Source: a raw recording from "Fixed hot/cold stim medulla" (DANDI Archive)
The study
Live larval zebrafish are imaged while the water flowing past them is warmed and cooled, to ask how neurons of the medulla represent hot and cold. Optical planes are recorded one after another, each during its own run of the same roughly 18 min temperature sequence.

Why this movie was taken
It is one plane (index 0) of the series from fish 88, 6 days post fertilisation, nac -/-; Elavl3-H2B:GCaMP6s. It is aimed at the medulla, but the field can include neighbouring regions. Each small spot is a neuronal nucleus, brighter when its neuron is active. One grey panel, 0-1068 s, 171 frames, each a 6.3 s average, so faster changes are blurred; pixels 0.893 µm. Approximate temperatures: 24.4 °C at start; cooling to 18.5 (28-77 s); stepwise warming with partial cooling between steps, to 33.2 (77-222 s); near 32 until 308 s; cooling to 18 (308-411 s), held to 496 s; 25 from 542 to 626 s; 32 from 659 to 733 s; back to about 25 (805 s); cooling to 18.4 (864-919 s), held to 970 s; warming to 29 (970-1006 s); cooling to 25 (1022-1050 s); warming to 30.3 at the end. No motion or bleaching correction; fixed contrast, gamma 0.75; the focal plane may drift and orientation may be rotated or mirrored. The recording was not chosen for what it shows.

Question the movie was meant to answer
Does nuclear fluorescence change with water temperature in this plane, and if so in which cells, when, and with warming, cooling or neither?

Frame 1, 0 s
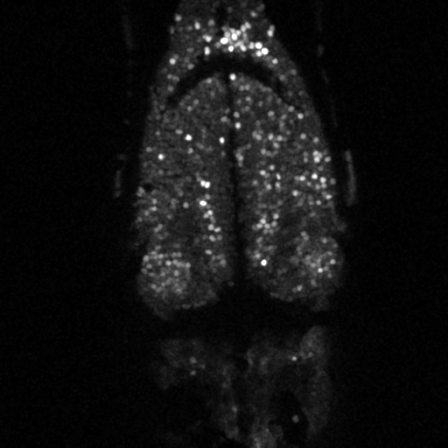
The movie shows the brain of a live larval zebrafish, with GCaMP6s confined to the neuronal nuclei. When a neuron fires, calcium enters the cell and reaches the nucleus, where the indicator brightens and then fades over seconds. Dark bands with few nuclei are probably neuropil, fibre tracts or ventricle. Two large halves meet at a dark midline and are probably hindbrain. The tapering end, with its arched cell-poor band and dense cluster of bright nuclei, is probably caudal, toward the spinal cord. The dim tissue beyond the rounded lobes may be a more rostral region, but one plane cannot settle this.

In other larval zebrafish work, trigeminal and other somatosensory neurons detect heat and cold, and hindbrain circuits turn those inputs into rates of change, sustained levels and swimming commands. Repeating warming and cooling tests whether neurons here follow temperature, its direction of change, or neither.

At about 24.4 °C, before the first cooling, most neurons are dim. Brighter ones form a paramedian chain in one half, looser clusters in the other, and groups in the lateral lobes. This could be ongoing firing, strong indicator expression or a tilted plane, so a single frame reveals no thermal tuning.

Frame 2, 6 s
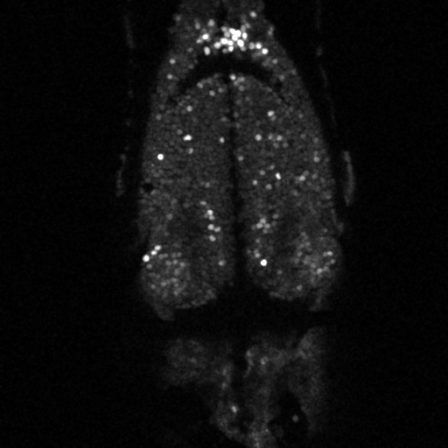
Many neurons across both halves are falling quiet together while the water is still near 24.4 °C, so temperature is not driving this change. The lateral group in one half and part of the opposite paramedian chain fade most. H2B-GCaMP6s loses its signal over several seconds, so this is probably the tail of a burst of activity at or just before the start, such as a swim bout or a response to the onset of scanning.

The decline is selective. A compact paramedian group and several isolated nuclei stay bright in the same places, one nucleus beside the fading lateral group brightens, and a few cells at the edge of one lateral lobe switch on. The presumed caudal cluster also gains bright nuclei, so activity there rises as the rest subsides. A small change in focal depth could contribute, especially in the dim presumed rostral tissue, whose outline has altered. This early settling makes the first frame a poor baseline for the coming cooling.

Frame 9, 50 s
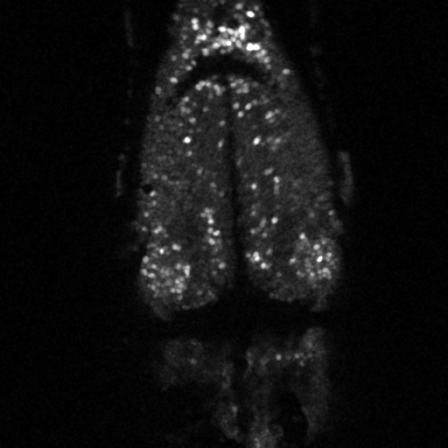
Neurons of both halves switch on together at 50 s, midway through the first cooling, after some 30 s of near quiet. The paramedian chains, faded by 25 s, relight in nearly the same places as at the start. Neurons flanking the midline beside the arched band and cells around the presumed caudal cluster join them. This recruitment takes about one frame, whereas cooling is gradual, so it is more likely a swim attempt than a direct readout of temperature. Nuclei streaked in one half suggest the brain moved, so some local changes there may be focal shift.

The lateral lobes behave differently. Their neurons are already brightening at 25 s, around cooling onset, gain a little by 44 s, and then jump with everything else. They could carry a cooling signal, but the timing is too close to call. A row of nuclei in the presumed rostral tissue also lights from 44 s. Only recurrence during later coolings can separate cold drive from movement.

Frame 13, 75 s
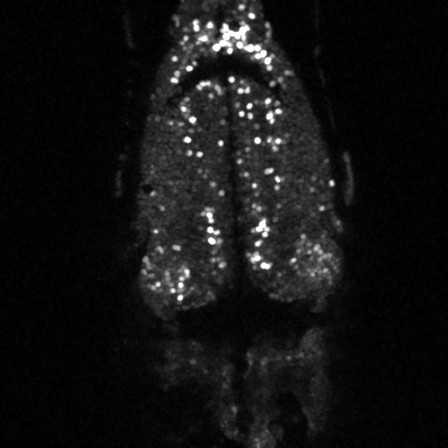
Neurons beside the midline near the arched band fire in a second shared burst at 75 s, as cooling bottoms out near 18.5 °C. Many of them lit at 50 s, faded by 63 s, and now return within one frame on both sides, together with more of the presumed caudal cluster. Such abrupt, paired recruitment again suggests a swim command, although no nuclei are streaked this time, so movement is not evident.

The paramedian chains behave differently. They stay bright throughout, and one keeps gaining active neurons from 57 to 75 s. That outlasts the several-second decay expected after a single burst, so these cells probably keep firing or fire repeatedly; a cold-sustained drive is possible.

The lateral lobes also stay active. One keeps brightening until about 69-75 s while its bright members change, and the other holds close to the level it reached at 57 s. Activity that builds and persists as the water nears its coldest fits cold drive, though feedback from the two bursts could contribute. The presumed rostral row fades.

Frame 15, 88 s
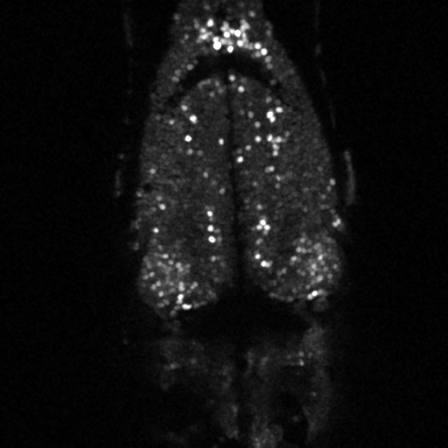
Neurons of both lateral lobes stay active as the water starts to rewarm from 77 s, while it is still only about 21 °C. One lobe has begun to decline from its peak near the end of cooling and the other is unchanged, so warming has not switched them on; persisting cold drive is the simpler explanation. At 88 s small groups at the far margins of both lobes light up, along with cells at the outer edges of the hindbrain. These newly lit cells could be early responders to warming, but a small focal shift could also reveal them. In one lobe several nuclei bright at 75 s fade as neighbours rise, so membership is changing.

Meanwhile, most neurons flanking the arched band dim progressively, as expected of indicator decay after the 75 s burst. One cell beside the midline brightens instead, so the decline is not universal. The paramedian chains thin to a bright core that is still lit in cold water; loss of burst-driven members around a cold-driven core would explain this.

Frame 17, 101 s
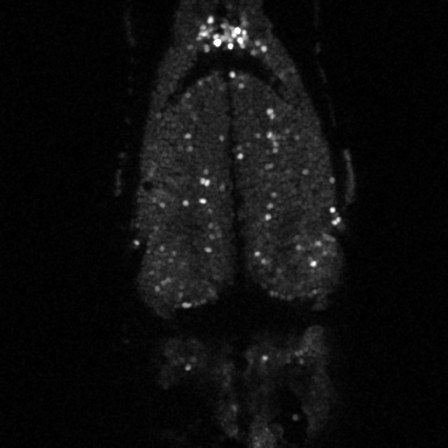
Different neurons take over in the paramedian chains as rewarming proceeds. The set that was bright in the cold fades at 94 s and further by 101 s, with dim nuclei still visible in nearly the same places. At 101 s new cells switch on within one frame in both halves, mostly toward the arched band. A warming response or a different motor command could drive them. The old set's fading fits loss of cold drive, with some lag from indicator decay.

Both lateral lobes quieten over the same frames, as the water passes about 22-24 °C, leaving few active neurons. Because most of them were active through the cold and stop together with the cold-active chain cells, loss of a shared cold drive is the simplest reading. The cells at the outer edges of the hindbrain behave differently: a small group on one side stays bright, and one opposite brightens strongly. They may be cranial sensory ganglion neurons, possibly responding to warming.

A few isolated nuclei in the presumed rostral tissue also brighten. The presumed caudal cluster's core stays bright throughout, arguing against simple cold or warm drive there. A slight focal shift may contribute to some changes.

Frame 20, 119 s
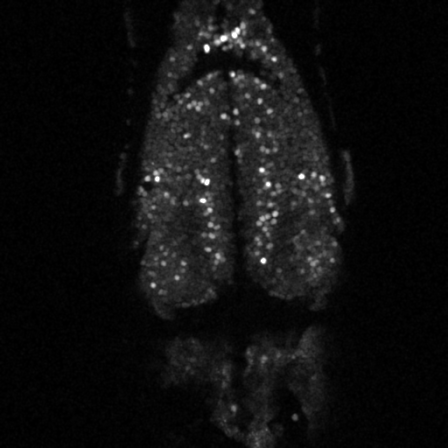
Neurons on both sides of the hindbrain are recruited in two stages as the first rewarming ends near 25 °C and the water begins to cool slightly. A few paramedian and midline cells and the lateral margin beside one lobe brighten by 113 s. By 119 s, within one frame, both paramedian chains fill with active nuclei, along with paired lateral groups and cells along the arched band. Such abrupt, symmetric recruitment suggests a swim command. Since warming stopped at about 106 s and the water is near 24 °C, it is not a direct response to warming, though the preceding warming could have made a swim likelier.

The lateral lobes, quiet at 101 s, regain only a few active cells. Three nuclei that came on in one paramedian chain by 101-107 s are still bright at 119 s.

The outer-edge cells stay bright while the water warms and fade steeply between 107 and 113 s, just as warming stops. That fits a transient response to warming, rather than to warmth itself, although one cycle cannot establish it. The presumed caudal cluster also loses many bright members, leaving a smaller core while dimmer cells around it brighten, so its activity is not constant.

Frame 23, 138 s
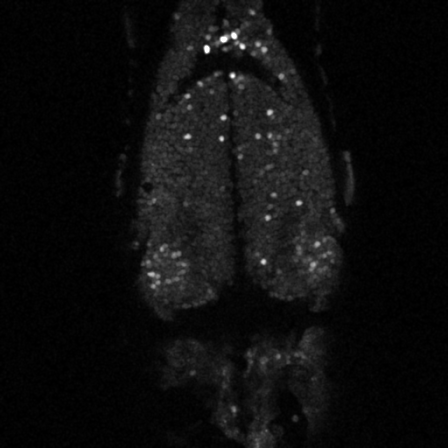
The burst at 119 s ends, and the lateral lobes then switch on by themselves. Both paramedian chains and the paired lateral groups fade by 126 s and are nearly silent by 132 s, so the event was brief. This roughly 13 s decay strengthens the case that the chains kept firing between 50 and 75 s, when they stayed bright. The chain nuclei that outlasted the start of the burst fade too, and one whole chain is dark.

A few neurons rise as the rest decay: one close to the midline and one lateral to the opposite chain brighten from 126 s, and another in that chain by 138 s. The water is still cooling slightly, by about 1 °C, so warming does not explain their onset; they could be firing late or spontaneously.

At 138 s a group of neurons in each lobe lights without the chains and without visible brain movement, just as the water turns toward warming. The lobes therefore have a drive separate from the presumed swim bursts. Most of these nuclei are not the ones that were bright in the first cold period, so a different lobe population is probably responding. The presumed caudal core stays bright.

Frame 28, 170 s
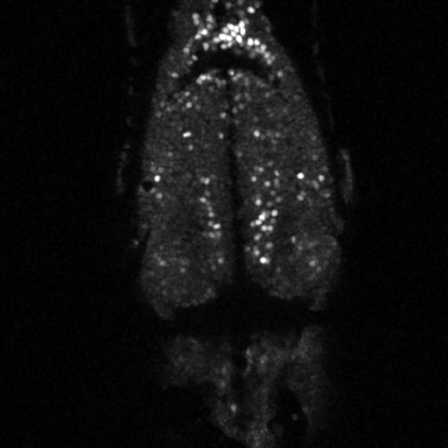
The hindbrain goes through two rounds of recruitment during stepped warming, the first probably a swim attempt. Both lateral lobes are most active near 144 s. A few paramedian and edge neurons join in one half by 151 s, and at 157 s both paramedian chains and the presumed caudal cluster light together. Nuclei are streaked in that frame, so the brain moved; this supports a motor origin, though the blur makes individual cells hard to follow.

The chains thin by 163 s, then fill again at 170 s, more strongly in one half, with paired lateral cells and neurons along the arched band. No streaking accompanies this second burst, so it could be another command or a heat-driven response near 30 °C. The presumed caudal cluster remains widely recruited from 157 s and is strongest at 170 s, suggesting continued firing beyond a single burst.

The lobes fade by 163 s and are mostly dim at 170 s, skipping the second burst. This further separates them from the chains. It fits a transient response to a warming step, although the focal plane starts to shift near 170 s and may exaggerate their final dimming.

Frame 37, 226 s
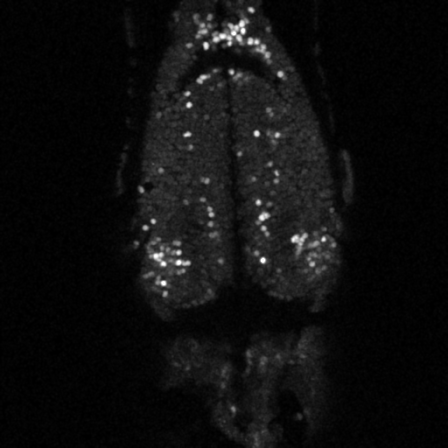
The hindbrain falls quiet during partial cooling to 28 °C and the start of rewarming, then fires in sequence near the heat peak: paramedian chains first, lateral lobes most strongly afterwards. The chains fade by 188 s and stay sparse until both refill at 214 s, with slight smearing that suggests movement, so a swim command is again likely. From 220 to 226 s the chains are thinning while dense groups in both lobes blaze, after only modest activity at 214 s. These are mostly different nuclei from those active in the first cold period, so each lobe holds more than one thermal population. With the temperature peaking near 33 °C, heat or feedback from swimming could drive them. Their near silence from 188 to 207 s, at 28-31 °C, implies a threshold above about 31 °C rather than smooth tracking of warmth.

The presumed caudal cluster shrinks by 201 s and returns with the 214 s burst, so its activity follows motor-like events more than I suggested. One edge neuron is very bright at 201 s and gone by 214 s, while neighbours brighten by 226 s. One chain neuron stays lit throughout. A focal shift at about 175-190 s makes changes then less certain.

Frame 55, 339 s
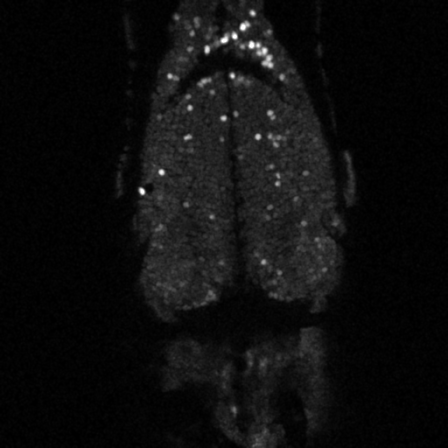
The hindbrain keeps firing in bouts while the water is held near 32 °C, then quietens as cooling begins at 308 s. Both paramedian chains are recruited within one frame at 264 s and again at 295 s, with brain displacement or streaking both times, so both are probably swim attempts. At 302 s one chain remains fuller while the other fades. The presumed caudal cluster expands with both bouts and shrinks between them, strengthening its motor link. Since temperature is nearly steady, these bouts need no thermal change, though heat may make them more likely.

The lateral lobes' heat-peak groups adapt. They mostly fade after 226 s, except one compact group that stays bright to about 251 s, and they are quiet by 320-339 s. They do not respond to the onset of cooling.

A few neurons hold longer. Three small nuclei beside and lateral to the arched band, on both sides, stay bright through the whole hot hold and begin to dim only after cooling starts; they are candidates for sustained warm drive. An edge cell is bright from 283 s, before cooling, and strengthens to 320 s; a nearby hindbrain neuron rises around cooling onset and stays bright. The second is a candidate cooling-responsive cell, needing repetition. One midline neuron joins by 339 s.

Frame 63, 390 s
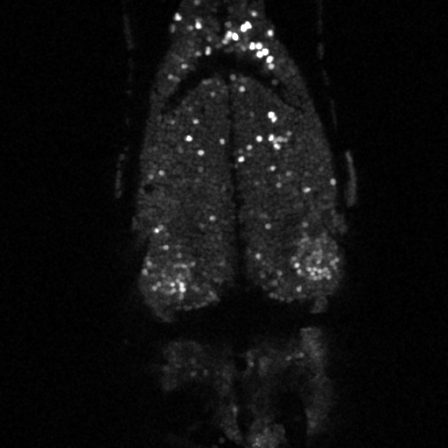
Neurons in both hindbrain halves and the lateral lobes are recruited gradually as the water keeps cooling. In one paramedian chain, a close pair brightens from about 352 s and stays bright, as does a neuron beside the midline that first appears at 346 s. In the other chain, two neurons strengthen by 383 s. This staggered build-up over about 40 s, without nuclear streaking or any shared jump, is unlike the abrupt presumed swim bursts and fits cold drive better, though internal state could also change slowly.

Both lobes start filling by 358 s and are densely active at 390 s. Quiet at cooling onset, they may need the water to fall below some temperature, roughly 25 °C. They also filled during the first cooling, so this is a repeat, and many of the same nuclei take part while the heat-peak groups stay silent.

The candidate cooling-responsive neuron fades by 358 s and its edge neighbour is lost by 383 s, so neither follows continued cooling. The midline neuron by the arched band also peaks around 358-371 s, then drops. The presumed caudal cluster brightens steadily without a burst, so motor-like events are not its only drive.

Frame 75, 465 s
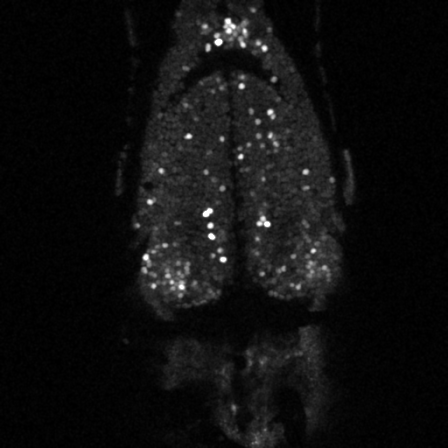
Neurons in a paired medial strip, within the rostral stretch of the paramedian chains, switch on as the water reaches its coldest and keep firing through the hold near 18 °C. In one half, a string of nuclei first glows at 402 s, brightens by 415 s, gains members by 427 s and remains bright at 465 s. Opposite, one cell leads at about 396-402 s and two close neighbours join by 440 s. This minute-long activity far exceeds decay after a burst, and no nuclear streaking or shared jump accompanies it. Several of these nuclei also stayed bright through the first cold period, at 57-88 s, and were dark by 101 s after rewarming. Cold-sustained drive is therefore the best explanation, although bursts overlapped the first cooling and a lasting internal state could look similar. The next rewarming will test them again.

Other neurons do not hold. One lobe dims progressively from 390 s while the other keeps changing members, consistent with adaptation in part of the population. The close pair in one chain stays bright, but several neighbours weaken. The presumed caudal cluster broadens around 415-427 s, then contracts toward the midline.

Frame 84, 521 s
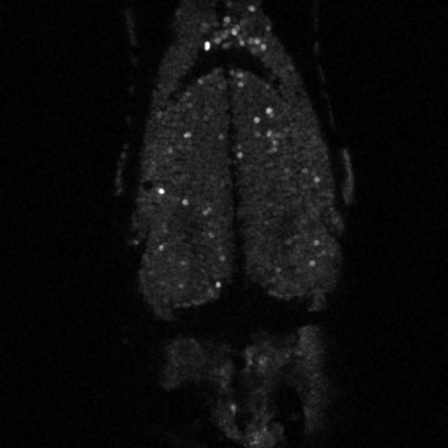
The cold-active neurons of the paired medial strip switch off as the water rewarms, passing the test set by the last note. In one half, the string stays bright through the hold and is still strong at 503 s, just after warming starts at 496 s, then dims by 515 s and is almost dark at 521 s, near 22 °C. Opposite, two of the three cells weaken before warming, probably adapting, while the third fades with the string. Onset near 18-20 °C and loss soon after rewarming fit sustained cold drive; with an indicator that takes seconds to clear, no added inhibition by warming is needed, though it is possible.

Neurons of both lateral lobes also stay active to 503 s and then collapse, so the adaptation I suggested was partial. The presumed caudal cluster weakens more gradually, except for one edge neuron that brightens from 477 s and persists.

The close pair in the opposite chain is still lit at 521 s but is dimming, so it too prefers cold and switches off at a higher temperature. The surrounding tissue is in steady focus, so this is not focal loss. The edge neuron beside one lobe that lit during the first rewarming fires again, peaking at 515 s. One lateral neuron brightens abruptly by 521 s, with a weaker neighbour already rising at 515 s; all three are candidate warming responders.

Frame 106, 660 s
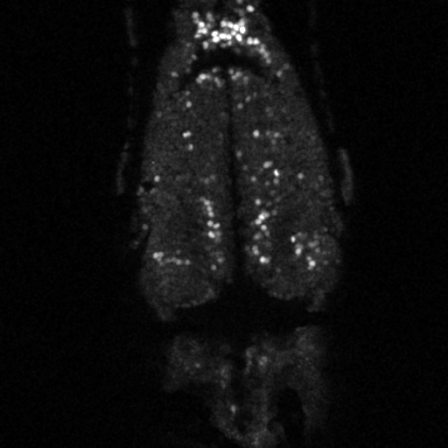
Neurons throughout the hindbrain fire together from 647 s, late in the warming from 25 to 32 °C, and are still active at 660 s. At 635 s, early in that warming, the medial strips held only a few active cells. At 647 s, within one frame, nuclei are streaked and strings light in both strips, along with much of the presumed caudal cluster; by 660 s the lateral lobes have joined unequally. Abrupt recruitment with movement marks a probable swim attempt, likely made more probable by heat. Some of the strip nuclei are the same ones that stayed lit in the cold, so those cells are driven both by sustained cold and by motor-like bursts.

Activity also waxes and wanes at a steady 25 °C: lobe and edge cells rise at 591 s and largely subside by 616 s, so these need no thermal change. The bright arched-band cells at 547 s coincide with a temporary focal shift at about 534-565 s and may only have come into the plane. The candidate lateral warming responder is gone by 547 s and does not clearly return with this warming, weakening its case as a warmth detector. The close pair, bright in the cold, is at an intermediate level at 25 °C and fades to background by 641-653 s as the water heats, which fits graded cold preference.

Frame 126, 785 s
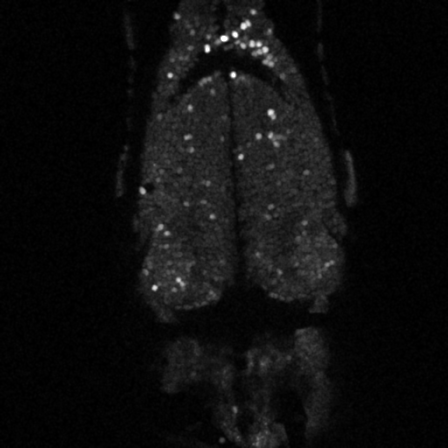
Heat-preferring groups in the lateral lobes fire again while the water is near 32 °C, along with more presumed swim bursts. One lobe's group peaks at 666-678 s and weakens by 704 s. Opposite, a dense group blazes from 685 to 722 s, dims by 741 s, just after cooling begins at 733 s, and is gone by 766 s. Largely the same nuclei fired near the first heat peak, so this is a repeated heat-linked response, although it adapts and differs between lobes. The three small nuclei near the arched band that held through the first heat are also bright again at 704-754 s and mostly fade by the end of this interval. As the water cools, other lobe cells appear, in the rostral part where the cold-active nuclei lie; warm- and cold-preferring cells therefore share these lobes.

Both paramedian chains and the presumed caudal cluster are recruited abruptly at 691-697 s and again at 748-754 s, early in cooling, with brain displacement at each onset. Between bursts they go quiet, so heat does not sustain them.

The neuron beside the midline and the close pair that were active in the long cold period return by 766-785 s, as the water falls below about 29 °C; this repeats their cold preference. The midline cell at the arched band, lit since 704 s, stays lit through the reversal. A focal shift at 665-685 s weakens comparisons then.

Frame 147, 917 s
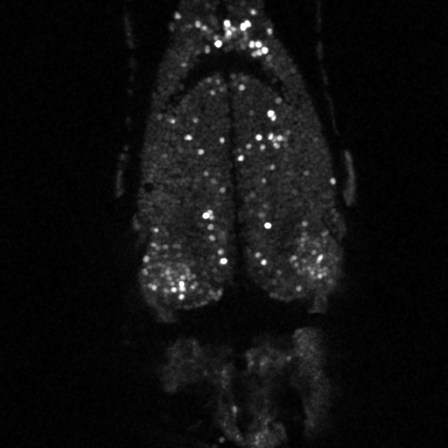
Neurons of the paired medial strip are recruited by cooling again, as in both earlier cold periods, which strengthens the case for cold drive. In one half, a cell only faintly lit at 25 °C is strong by 867-873 s, as cooling begins at 864 s. A neighbour overtakes it by 892 s, and a string runs toward the midline by 917 s, near 18.4 °C. Opposite, one neuron brightens by 892 s and strengthens. The build-up is staged, without streaking or any shared jump, so it is not a swim burst. The earliest cell also began near 23-24 °C in the long cooling, whereas most strip members join at about 18-22 °C, so cells differ in the temperature that recruits them.

Both lateral lobes, subdued at 854 s, refill from 892 s, again well into cooling. The nuclei that light are mostly those active in the earlier cold periods, while the heat groups stay silent.

The midline neuron and close pair stay lit at steady 25 °C, though the midline cell dips around 873-879 s, and both are brightest in the cold. Ongoing cooling is therefore not required, which suggests they report temperature level. The arched-band midline neuron fades as cooling deepens, as it did in the long cooling, and may be cold-suppressed.

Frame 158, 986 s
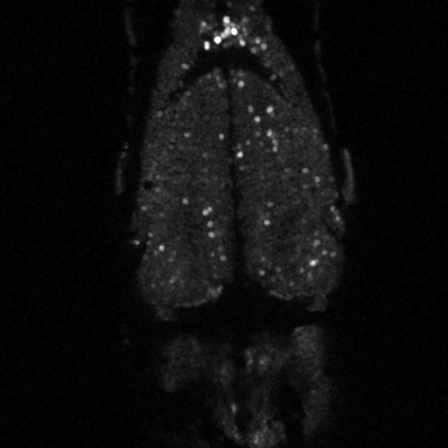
Neurons of the paired medial strip hold their firing through this cold period and shut down soon after rewarming begins at 970 s, as they did after the long cold hold. In one half the string strengthens by 930 s and stays bright to 974 s. Opposite, two neighbours again join the leading cell, by 942 s, and now persist through the hold, so adaptation is not obligatory. By 986 s the strip's cells are faint or lost. A small brain displacement may exaggerate this, but the string's dim nuclei remain in the same arrangement. Recurrence in every cold period makes sustained cold drive the best reading. The cells go quiet near 22 °C, within the range where they were recruited, and the indicator itself takes seconds to clear, so a simple cold threshold is enough.

The lateral lobes also collapse after 974 s, one having just gained active cells. The close pair, lit through the cold, dims with warming as well. The presumed caudal cluster's midline core instead brightens as its flanks fade. The edge neuron that fired during the two earlier rewarmings from cold is bright again at 980-986 s, which makes it the best candidate for a response to rewarming itself. A few other lateral neurons appear by 986 s, though focal shift could reveal them.

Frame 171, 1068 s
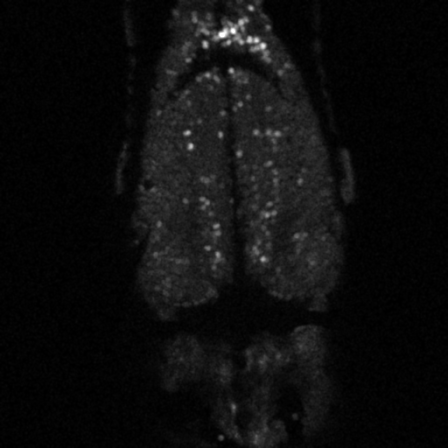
Paramedian chain neurons fire with both final warmings. Some chain cells fill at 1011 s, near 29 °C, empty by 1043 s and refill across both halves at 1061-1068 s near 30 °C with a broader presumed caudal cluster. Heat-promoted swim commands probably explain this, since these cells have also fired without thermal change. The bright cells flanking the midline at the arched band from 999 to 1024 s are less certain: the focal plane shifts then, and the same bright cells appeared during the similar shift near 547 s. The neuron that rises from 999 s in one half and stays strong into recooling was also bright in that shift, so neither is good evidence for a warming response.

The close pair nearly vanishes at 1005-1018 s, partly returns by 1043 s as the water recools, and is lost again at 1068 s. Focal shift contributes to the first loss, but its repetition in warm water fits this pair's cold preference. The neighbouring midline neuron changes less consistently.

One lobe's heat group brightens at 1018 s near 29 °C, and both lobes refill at 1055 s, unevenly and without the chains, just after cooling turns to warming. Both events soon fade, again suggesting a separate, transient drive.

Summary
Neurons in both presumed hindbrain halves fired in overlapping patterns, reported by nuclear GCaMP6s as calcium rose and slowly cleared. After widespread activity subsided over the first seconds, the paramedian chains were recruited abruptly at 50, 75, 119, 157, 170, 214, 264, 295, 647, 691-697 and 748 s. Nuclear streaking or brain displacement at several of these supports swim attempts, although behaviour was not recorded. Eight of the eleven began at about 28 °C or above, and none occurred during the two long cold holds.

A second pattern was sustained and cold-linked. Medial-strip nuclei, a close paramedian pair, a neuron beside the midline and many lobe neurons brightened in cold water and faded on rewarming. The strip was lit at 57-88 s, from about 402 to 509 s, and from about 892 to 980 s.

The lateral lobes held two groups. One filled in all three cold periods; another, mostly different nuclei lying more caudally, fired near both heat peaks (220-251 and 666-722 s) and then adapted. The presumed caudal cluster grew with most chain bursts and also brightened slowly in two of the coolings.

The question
Yes. Nuclear fluorescence changes with water temperature, most clearly with cold. About a tenth of the nuclei examined (46 of 454) stayed brighter in all three cold periods than at 25 °C or in the heat; shifting the recording in time against the stimulus gave at most one. Their rise was mostly several-fold, far more than the 10-20% brightening of the background. They include medial-strip, lobe and scattered paramedian neurons, and other planes of this fish and a second fish contain similar cells. Swim-like bursts overlap the first cold period, but not the second and third. Some strip cells also join bursts, so cold is not their only drive.

Warm responses are fewer and less certain: the lobe heat groups and three small nuclei near the arched band repeated in both hot holds, and one edge neuron fired at each rewarming from cold. Most other chain activity was brief and did not track temperature. Arched-band changes near 547 and 1011 s coincide with focal shifts and should not be read as tuning. Unrecorded behaviour also limits certainty.

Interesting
First, cold-driven cells had different set points. The close pair was already bright at 25 °C and was lost in heat, whereas most strip cells switched on at about 18-22 °C and off near 22 °C. A graded cold signal read out by cells with different thresholds could explain this. I am fairly confident of the pattern, less so of the mechanism. Slow ramps with holds at intermediate temperatures would test it.

Second, each lobe contained a cold-active and a heat-active group whose patterns recurred and barely overlapped. Frame-to-frame changes in the lobes followed the chains only weakly, so they may carry sensory or internal-state signals separate from swim commands. I am confident of the two patterns, less so of their meaning. Tail recording with randomised temperature steps and constant-temperature flow switches would test it.

Third, the presumed caudal cluster rose and fell with most chain bursts but kept a bright core. The core could be tonically active or simply express more indicator. Registration to a brain atlas, a calcium-insensitive nuclear marker and electrical recording would distinguish these.

